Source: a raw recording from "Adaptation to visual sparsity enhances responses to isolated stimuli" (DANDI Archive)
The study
The authors use two-photon imaging of genetically targeted motion-vision neurons in the optic lobe of living, head-fixed Drosophila viewing light and dark patterns. They ask whether and how these neurons adapt to stimulus sparsity, that is, whether contrast changes are rare and isolated or dense.

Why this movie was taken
It is one of many recordings across cell types (others include Tm1, Tm2 and L3), collected to compare responses under different stimulus statistics; it was not chosen for what it shows. Tm3 neurons, medulla cells of the ON (brightening) pathway, express GCaMP6f (brighter = more calcium) in a female 2-7 days old. One optical plane. Top: fluorescence. Bottom: difference from each pixel's median in this clip (grey none, white brighter, black dimmer). The clip is the first minute (0 to 59.69 s) of a 15 min recording; 195 frames, each averaging 4 raw frames, about 0.31 s apart at the stated 13 frames/s (the file also carries a conflicting rate of 3). Stimulus identity and times are not recorded; scale unknown. Images are background-subtracted and smoothed; large alignment jumps were undone in 13 raw frames, and remaining whole-image jumps are not neural. Speckle is photon noise; paired black and white edges may be motion; faint stripes may be stray stimulus light. No bleaching correction; orientation may be rotated or mirrored.

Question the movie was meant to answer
Does Tm3 calcium change during the recording, where and when, and are changes local or shared across the field?

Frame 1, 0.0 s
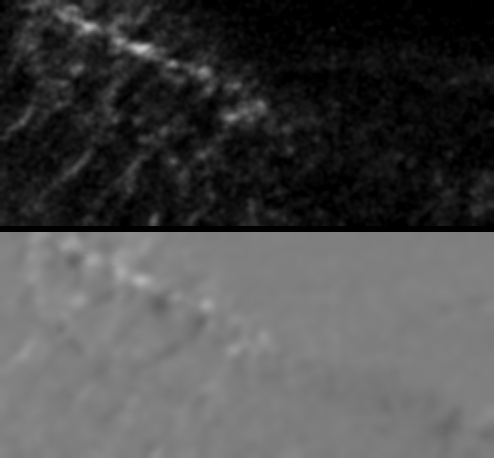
Tm3 neurons carry brightening signals through the medulla. Each cell sends a neurite down through the medulla layers, branches at several depths and continues to the lobula. From other work, light hyperpolarizes L1 cells, which then release less inhibitory glutamate (PMC6845231). Tm3 is thereby disinhibited and depolarizes, calcium enters, and its cholinergic terminals excite targets including T4, the ON direction-selective cells (PMC5435463). Neighbouring columns view neighbouring points in space, so a small bright object should raise calcium in a few columns and a full-field flash in many. The experiment asks whether this response is rescaled when contrast changes are rare rather than dense.

At the start, GCaMP6f is brightest in a beaded band, probably Tm3 arbors in one medulla layer, although Tm3 spreads over more than one column, so a bead need not be a single column. Thinner neurites run across the layers away from it, and beyond the band the layer continues only as faint outer arbors, below their clip median. Several beads in the band are above their median, which would fit modestly raised calcium. However, some have dimmer flanks, as a small tissue displacement would produce, and unbleached indicator would also favour early brightness. A single frame therefore shows where Tm3 processes lie, but not yet whether they are responding.

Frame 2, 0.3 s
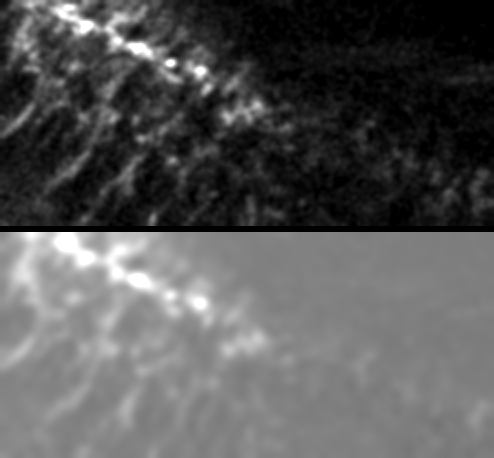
Calcium rises in many Tm3 neurons at once, within about a third of a second. GCaMP6f more than doubles in the beads of the arbor band, nearly doubles in the dimmer cluster continuing its line, and gains clearly in the neurites crossing the layers and in the outer arbors farther along the layer. The same structures brighten in place without the dark flanks of the first frame, which argues against sideways movement, and bleaching could only dim them. The gain is uneven, far larger in the band than in a remote thin process, so a simple change in excitation is unlikely; a focus shift is harder to exclude from one step.

A broad brightening would cause such a shared rise, by relieving many columns of L1's inhibition together. However, the rise comes as the recording starts, and in other recordings of the study that include their own start, OFF-pathway and lamina cells also gain signal within the first second. It may therefore be a response to the laser or display coming on, or partly a start-up effect, rather than to a programmed ON stimulus. The larger gain in beads probably reflects more calcium entry and more membrane and indicator in arbors than in thin neurites.

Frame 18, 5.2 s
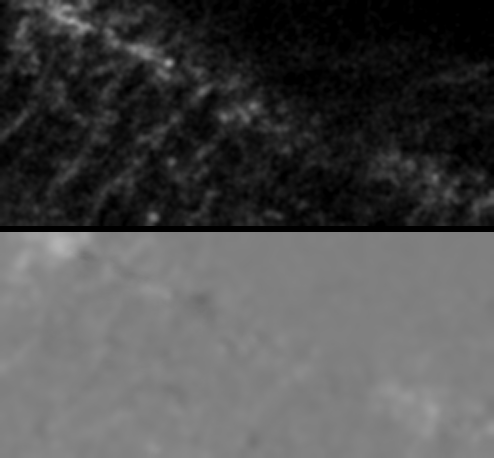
Tm3 calcium does not hold after the shared rise. It falls, rises and falls again, and by 5.2 s it is near its median everywhere except the band's far end, away from the cluster, which stays clearly raised. GCaMP6f in the band's middle loses most of its gain by 1.2 s, while the far end keeps about two thirds of it, rises again at 1.5 s and decays only over seconds. Both brighten once more at 3.7 to 4.0 s and then fade along with the neurites crossing the layers. The quick falls fit brief calcium entry followed by clearance, and bleaching cannot explain the recoveries.

The columns also stop acting as one. At 3.7 s the main band is raised while the outer arbors farther along the layer are near median; at 4.3 s those arbors brighten strongly as the band weakens, and they keep a slight excess at 5.2 s. Different columns were therefore probably driven at slightly different moments, as a patterned or moving stimulus would do, though a tilt in focus could contribute.

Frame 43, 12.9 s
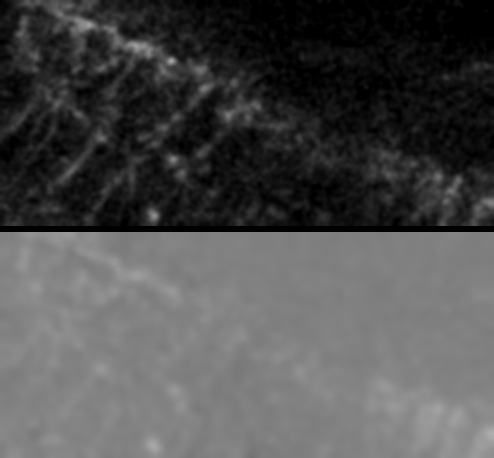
Tm3 neurons pulse together about every two seconds, as a repeated brightening of their visual field would cause. After the rise at 4.3 s, GCaMP6f surges in the outer arbors at 6.2 to 6.5, 8.3, 10.5 and 12.3 s, with cluster, deeper beads, neurites and band taking part, and falls between surges, lowest around 9.5 and 11.4 s. The pulse at 12.3 s is the strongest of these, more than doubling signal in the cluster and outer arbors, and is already fading at 12.9 s. Such a steady beat is hard to attribute to spontaneous activity or tissue drift.

The columns do not keep exact step. In the earlier pulses the band's middle peaks about half a second before the outer arbors, near 5.8 and 7.7 s, but by 12.3 s all rise together, so the drive may reach different columns at slightly different moments. Between pulses the outer arbors, cluster and a deep bead weaken together, which fits shared clearance. One beaded neurite descending from the band brightens along its length with the pulses, probably because depolarization spreads through the cell and opens calcium channels at several layers.

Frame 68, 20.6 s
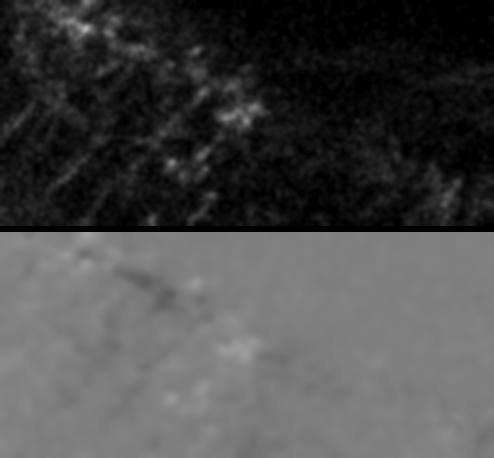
The two-second beat continues for two more pulses and stops, after which calcium surges in a restricted group of Tm3 processes. At 14.5 s and again at 16.3 to 16.6 s the cluster and outer arbors brighten, the outer arbors about as strongly as in earlier pulses. The band follows weakly, rising only from well below median back to about median, so its resting signal has sunk through less calcium, bleaching or a focus drift. No shared pulse comes two seconds later, as if the rhythmic drive had ended.

At 18.8 s the band's middle and the neurites beneath it brighten alone for about one frame. At 19.4 s the formerly low cluster becomes the brightest structure, at about twice its median, together with beads deeper along the same cross-layer path, probably arbors of one or a few neighbouring columns; the band's middle and outer arbors are then below median. The cluster stays raised for about a second and has partly faded by 20.6 s. A small bright feature could drive such local responses. New beads suggest that focus also shifted, but the cluster's fall between the similar views at 19.4 and 20.6 s fits calcium clearance.

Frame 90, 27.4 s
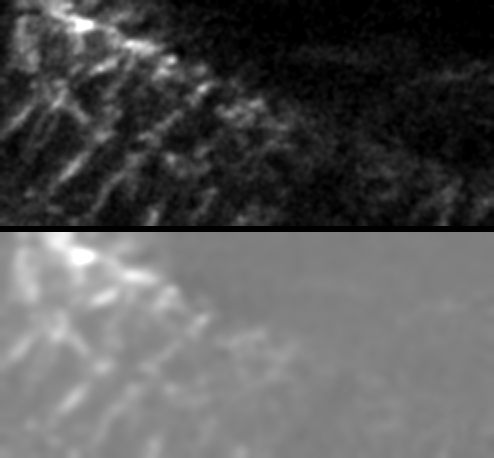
Tm3 calcium now peaks in different columns at different times. The cluster and its deeper beads brighten once more at 21.5 to 21.8 s while much of the band stays below or close to median. By 24.0 s the band, the cluster and many neurites have all dimmed. From 25.2 to 25.8 s calcium is raised in the band's middle and in the neurites beneath it, while its far end is still low; the middle eases at 26.2 s and rises again at 26.8 s. Only then does the far end join, climbing at 27.1 s and surging with its neurites at 27.4 s to the strongest signal of this interval, while the cluster rises only modestly and the outer arbors barely change.

Because arbors and the neurites beneath them rise together, each zone probably reflects whole columnar cells depolarizing. Neighbouring stretches of one layer changing oppositely strengthens the case for separately timed columns, though focus or tilt may add to it. Successive local brightenings, or a bright edge just entering the field at the far end, could produce this order. The low at 24.0 s need not mean inhibition, since the median includes active periods.

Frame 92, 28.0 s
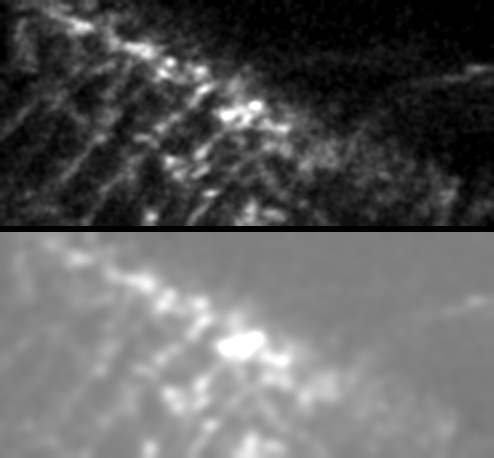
Tm3 calcium sweeps along the medulla layer from column to column within about 0.6 s. The band's far end is strongest at 27.4 s. By 27.7 s its middle peaks, the neurite beneath it lights along its length, and the cluster is rising. By 28.0 s the far end and middle are fading, the cluster is brightest at more than four times its median, and the outer arbors beyond it rise above median.

Because neighbouring columns view neighbouring points, a bright edge moving across the eye would probably relieve L1's inhibition in this order. Overlap between zones fits Tm3's multicolumnar input, known from other work (PMC5435463), and GCaMP6f's slow decay. Deeper beads and neurites below each zone rise roughly with it, as whole cells depolarizing would. A progressive focal tilt could contribute, but most arbors keep their shape and place while peaking in turn. A remote thin process also brightens, in time with the arbors beyond the cluster, so it may be another responding Tm3 process rather than a sign of tilt.

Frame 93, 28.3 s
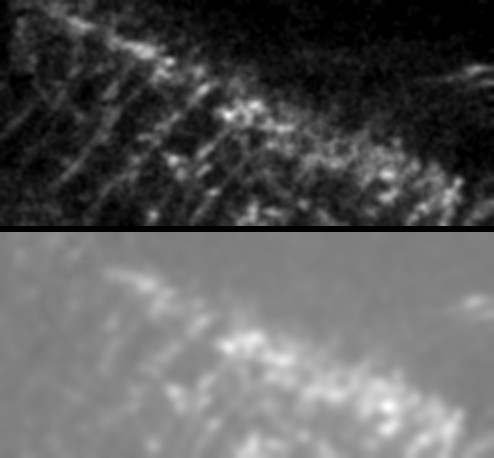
The calcium wave reaches the last Tm3 columns in view, about 0.9 s after the far end of the band was brightest, and they are still climbing. GCaMP6f rises throughout the outer arbors beyond the cluster, and in two beads and cross-layer neurites at their outer edge, which were faint at 28.0 s. Behind this front, the cluster drops to about half its peak, the band's middle fades further, and its far end, first to respond, is back near median.

Each column's response is therefore brief, probably calcium entry as local brightening relieves L1's inhibition, then clearance. A bright edge crossing successive receptive fields remains the simplest cause. Focal tilt may sharpen some newly visible beads, but the main arbors keep their places and the front continues in the same direction.

The outer arbors form a nearly continuous stretch of the layer, so their dimness beforehand probably partly reflected low calcium.

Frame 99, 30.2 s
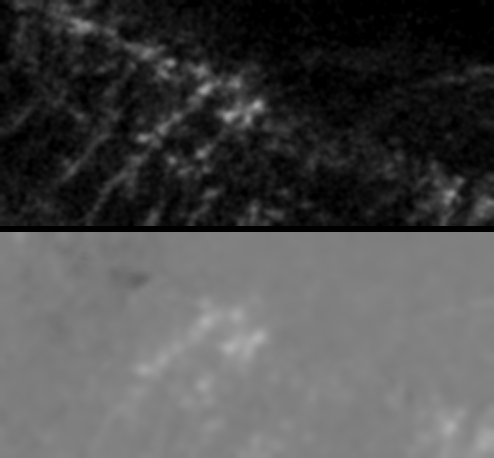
The calcium wave leaves the imaged columns, and a smaller response follows in a few Tm3 neurons. The outermost arbors and cross-layer neurites peak at 28.6 s, about 1.2 s after the far end. GCaMP6f then falls steeply across that half of the layer: by 29.2 s the arbors beyond the cluster keep about a fifth of their gain or less and the outermost about a third. Such a fast loss fits calcium clearance once the brightening has passed.

The cluster, still decaying at 28.9 s, rises again with its deeper beads and peaks around 29.5 s. The adjacent band follows at 29.8 s, and by 30.2 s the cluster is fading while the band's descending neurite is raised along its length, as depolarization of whole cells would cause; the outermost arbors also recover a little. This second response shifts back against the wave's direction, perhaps driven by a small bright feature or reversed motion. A slight focus shift may contribute, since the band's middle dips in a thin streak, but the cluster and its neurites keep their places.

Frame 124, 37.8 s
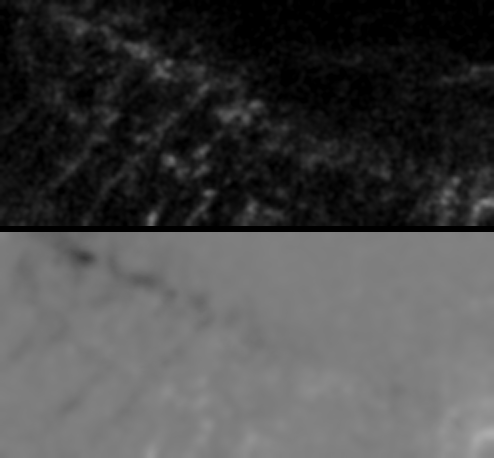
Tm3 calcium moves back along the band to its far end, returns to the cluster, and then subsides. After the cluster and its neighbouring neurite at 30.2 s, GCaMP6f is brightest in the band's middle at 31.1 to 31.4 s and in its far end at 32.3 s, at nearly twice median, with the neurites beneath raised. The order then reverses: middle and far end are raised together at 32.6 to 32.9 s, the band next to the cluster at 33.2 s, and the cluster around 33.5 s. These rises are weaker and slower than the preceding wave. A small bright feature moving out and back would fit, but separate local flashes remain possible.

By 33.8 s the band has dimmed and only the cluster is modestly raised, and around 36 s most columns are below median, probably because calcium has cleared with little new drive. At 37.8 s the band is still low, but the outermost arbors and a ring-like process beside them brighten. Deep beads sharpen too, so a focus shift may exaggerate the band's low, yet the outermost gain may equally be new calcium entering the last columns of the layer.

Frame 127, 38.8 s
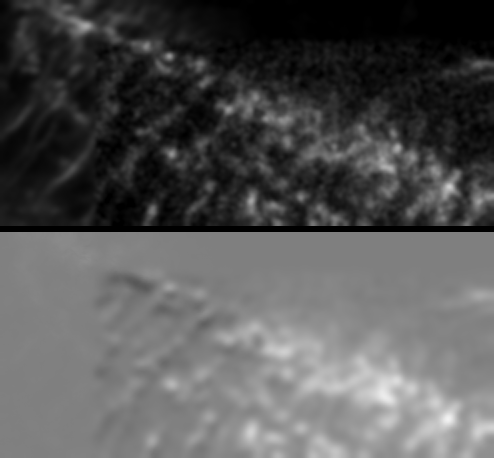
A second calcium wave crosses the Tm3 columns, this time opposite to the wave at 27.4–28.6 s. GCaMP6f surges first in the outermost arbors and cross-layer processes by 38.2 s, to more than four times their median. Arbors nearer the cluster join by 38.5 s, and by 38.8 s the cluster and deeper beads are raised while the outermost cells have fallen from their peak. The small rise in the outermost arbors at 37.8 s was therefore probably the start of this wave.

The same columns firing in either order suggests a bright edge sweeping the other way, relieving L1's inhibition column by column, rather than activity spreading along a fixed route. From other work, Tm3 itself responds to either direction; T4 extracts direction by comparing input timing.

The tissue jumped at 38.8 s, so the band's far end is only median fill and its middle shows displacement edges; neither yet reveals whether the wave arrives there.

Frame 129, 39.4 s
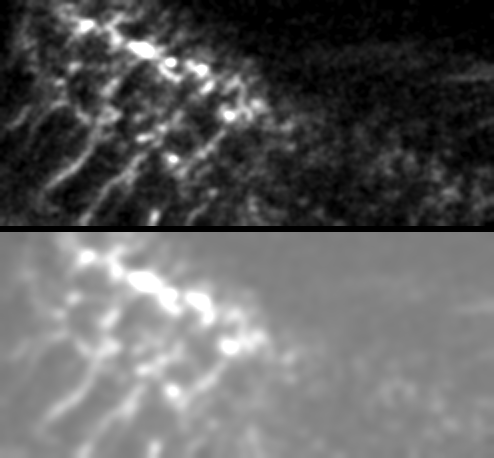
The second calcium wave does cross the rest of the layer, answering what tissue movement hid at 38.8 s. By 39.1 s the cluster peaks, the adjoining band begins to brighten, and the outermost arbors are fading. By 39.4 s calcium surges through the band's middle and far end and along several descending neurites, while the cluster has only begun to fall, to about three quarters of its peak, and the outermost arbors keep less than a fifth of theirs.

This is the order of the 27.4–28.6 s wave reversed. The front takes about 1.2 s to reach the far end, close to the first crossing time, as a bright edge returning at similar speed would produce. Columns would then be relieved of L1's inhibition in turn, each clearing its calcium once the edge has passed. Neurites brightening with the arbors above them fit whole cells depolarizing. Recovery from the jump probably sharpens the beads, and makes the cluster look more broken up than its signal is, but cannot easily explain opposite changes along one layer.

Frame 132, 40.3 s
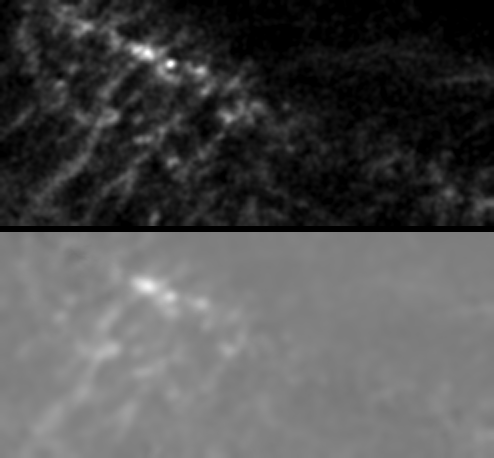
The second calcium wave passes the last Tm3 columns and then dies away, fastest at the two ends of the layer. At 39.7 s, GCaMP6f in the band's far-end bead and the processes beyond it is still rising or holding near peak, while arbors between the middle and the cluster are already falling. The wave therefore peaks at the far end nearer 1.5 s after it appeared in the outermost arbors.

By 40.0 s arbors and descending neurites dim together. By 40.3 s the far end and the outer arbors are close to median and the cluster is nearing it, as calcium clearance in whole cells would cause once the bright edge has left, but the band's middle and the stretch beside the cluster still keep a quarter to a third of their peak gain.

Clearance does not simply follow the wave's order: the far end peaks last yet returns to median before the middle. The middle may have taken in more calcium or still receive weak drive. A slight focus shift could also exaggerate the far end's loss. The middle loses only a little between 40.0 and 40.3 s, so its remaining signal is more than a brief flicker.

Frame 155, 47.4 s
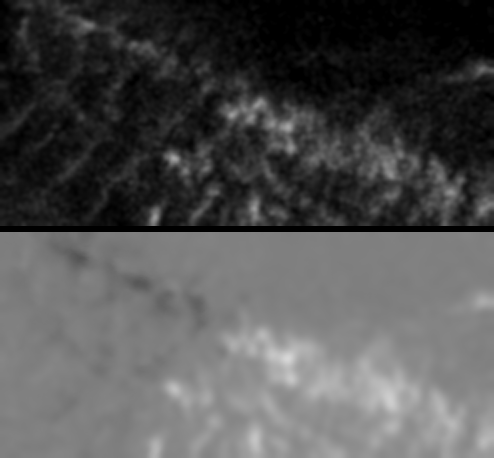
Tm3 neurons first fall quiet for several seconds, then a third calcium wave starts in the outermost columns and moves toward the cluster. The band's middle, still raised at 40.3 s, is below median by 41.5 s, so its lingering signal was a short tail rather than sustained drive. GCaMP6f stays low at 42.8 and 43.7 s. The middle and outermost arbors recover weakly at 44.9 s, then sink again by 46.2 s. These lows probably reflect calcium clearance with little ON drive; bleaching may deepen them, but need not imply inhibition.

The outermost arbors brighten at 46.5 s and approach four times their median at 46.8 s. Arbors nearer the cluster follow at 47.1 s, and by 47.4 s the cluster, its deeper beads and the arbors just beyond it are bright, the outermost have begun to fade, and the neighbouring band is still below median. A bright edge moving across the eye in the same direction as before the quiet spell would relieve L1's inhibition in this order. The remote thin process brightens with the arbors near the cluster, so it may carry Tm3 signal as well; a focus change could not easily produce this succession.

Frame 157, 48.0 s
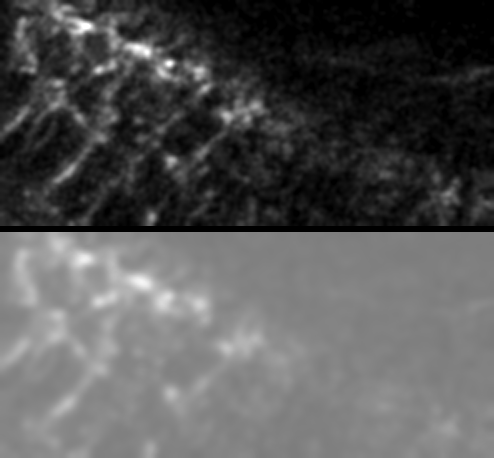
The third calcium wave sweeps on through the cluster and band, completing its crossing in the same direction as the second. By 47.7 s GCaMP6f in the outer arbors has already dropped steeply, the cluster peaks with its deep bead and the neurite joining them, and the band's middle climbs from below median. By 48.0 s, about 1.5 s after the outermost arbors first rose, the far end surges, the middle peaks, and the cluster has lost more than half of its gain.

A repeated bright edge moving the same way would relieve L1's inhibition in this order, with calcium clearing behind it. Descending neurites light up with the zones they serve, though some beneath the far end are raised at 47.7 s, before the arbors there peak; they may belong to middle columns whose neurites slant across the layers. The far end and middle gain only about half as much as in the second wave, so the drive may be weaker. Focus may add slightly, but it cannot easily produce this handover.

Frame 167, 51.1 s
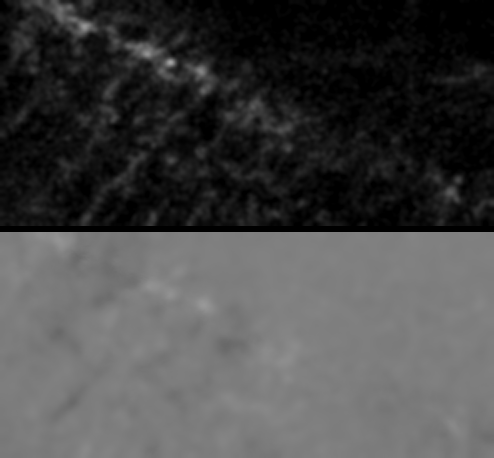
Tm3 calcium from the third wave clears within about 0.6 s, and the columns then show only brief, local activity. By 48.6 s GCaMP6f has collapsed across arbors and descending neurites together, leaving small residues in a bead at the band's far end and in the cluster. At 48.3 s the far end, reached last, keeps more of its gain than the middle, so clearance here roughly follows the wave's order.

The band's middle is back near median at 48.6 s, recovers with its neighbours at 48.9 to 49.2 s, and peaks at 49.8 s, well over half again its median, together with a neurite directly beneath it while the far end dips. At 50.8 s the far end brightens for a single frame as the middle returns to median, and by 51.1 s both are low. A simple tail of the wave would not rise again, so these columns probably receive weak new drive, perhaps a small bright feature shifting along them or noisy input, though slight displacement contributes. The dark patch in the cluster fits displacement better than inhibition. No further wave appears.

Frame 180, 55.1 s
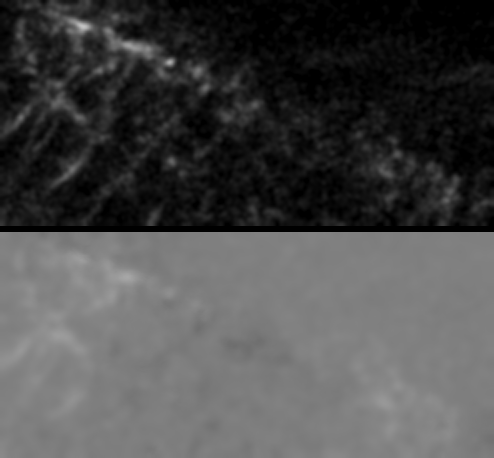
Tm3 calcium flickers locally, falls quiet, then rises at both ends of the imaged layer while the cluster between them stays low. Weak activity in the band builds by 52.3 s and narrows to its far end by 52.9 s, with the middle fading, perhaps as a faint bright feature shifts along the columns. By 53.8 s GCaMP6f is below median in band, cluster and neurites, and stays there at 54.5 s, which probably reflects clearance with little ON drive rather than inhibition.

At 55.1 s the band's middle and far end brighten, along with the crossing neurites beneath them and, more modestly, the outer arbors. Two separated bright features could relieve L1's inhibition at both places; a wave just beginning is also possible, but one frame shows no order. Those neurites were already faintly visible from 52.9 s, so focus had probably shifted toward them, yet their sharp gain in place, together with the arbors above, favours calcium entering whole cells.

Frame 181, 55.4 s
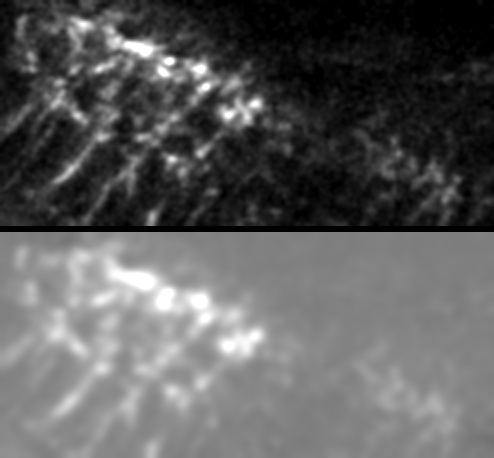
Calcium surges through the band and cluster within about 0.3 s, so the quiet cluster at 55.1 s was probably just late to respond. GCaMP6f, already raised in the band's middle and far end, climbs steeply through the middle, to about three times median, and the beads beyond it, and the cluster goes from below median to one of the brightest structures. Several descending neurites and the cluster's deep beads brighten along with the arbors above them, as depolarization of whole cells would cause.

The order resembles the first wave, from band to cluster, so a bright edge may again be relieving L1's inhibition column by column. However, the far end is still rising, though much less than in the first wave, and many columns rise together, so a broad brightening remains possible. The outer arbors stay only modestly raised; if this is a wave, they should surge next. Sharper neurites suggest a slight focus gain, but the gain differs widely between zones, from threefold in the middle to slight in the remote thin process, arguing against a field-wide increase in excitation.

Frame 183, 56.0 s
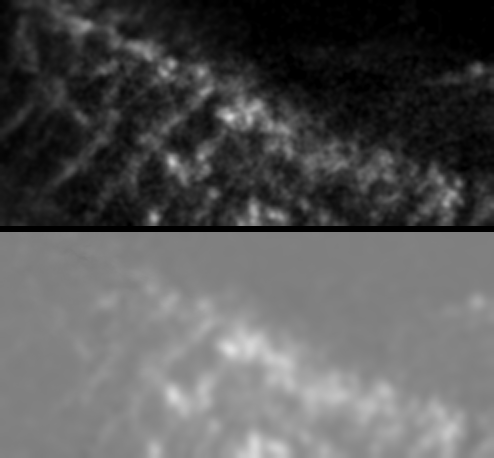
A fourth calcium wave is crossing the Tm3 columns, in the same direction as the first, which favours a moving bright edge over the broad brightening I left open at 55.4 s. By 55.7 s GCaMP6f has fallen steeply in the band and its descending neurites, while the cluster and its deep beads peak and the arbors just beyond jump to their peak. By 56.0 s the band's far end is near median, the cluster has lost half its gain, and a continuous stretch of arbors and deeper processes beyond it is raised. Columns are probably relieved of L1's inhibition in turn, then clear their calcium.

The outer arbors complicate a single front: part of them, modestly raised since 55.1 s, led the arbors nearer the cluster, perhaps because a second bright feature reached them. The blurred beads at 56.0 s suggest movement or a focus shift, so peak heights are uncertain, but the opposite changes along one layer are not easily explained that way. The remote process brightens in time with the arbors beyond the cluster, as in earlier waves, and so may carry real signal.

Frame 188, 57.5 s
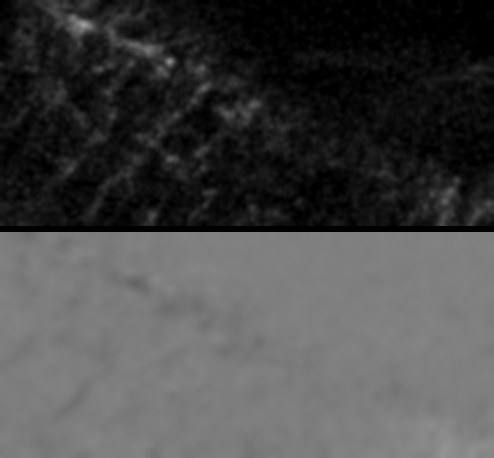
The fourth calcium wave reaches the last Tm3 columns and then dies away. GCaMP6f surges in the outermost arbors and their cross-layer neurites at 56.3 s while the cluster and its deep beads are already falling. The outermost columns' main response therefore does come last, about 0.9 s after the band's peak, so one moving edge explains most of this wave and my suggested second bright feature is needed only for their weak early rise.

Calcium clears behind the front: arbors between the cluster and the outer edge drop steeply by 56.6 s, while the outermost stay bright, fade through 56.9 s and keep only a trace at 57.5 s. They lingered after the first wave too, perhaps because they take in more calcium or are driven longer.

The band's far end dips below median from 56.3 s, then its bead reappears by 57.5 s. Focus or displacement probably contributes, since that bead blurs and sharpens again, so this is weak evidence for inhibition.

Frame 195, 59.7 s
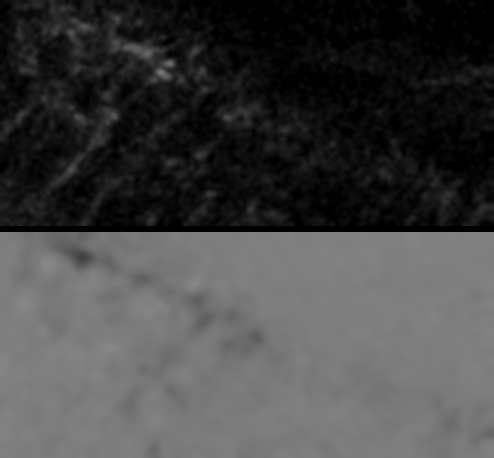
Tm3 neurons fall quiet after the fourth wave, and no fifth wave starts before the clip ends. The trace in the outermost arbors is gone by 57.8 s, and by 59.1 s GCaMP6f is below median along most of the layer. Calcium has probably cleared with little ON drive, but the plane also seems to shift: the band's far-end bead disappears while neighbouring processes and deep beads sharpen. This low is therefore poor evidence for inhibition, and bleaching may deepen it.

By 59.7 s the band's middle has climbed only partway back toward median and one neurite beneath it brightens along its length, while the far end and cluster stay low. That could be weak local drive to a few columns, or refocusing.

Over the minute, Tm3 calcium first pulses together about every two seconds until about 17 s, then changes locally, then travels column by column in four waves, two each way. Repeated broad brightening followed by moving bright edges is the simplest cause, though without stimulus times the clip cannot show adaptation.

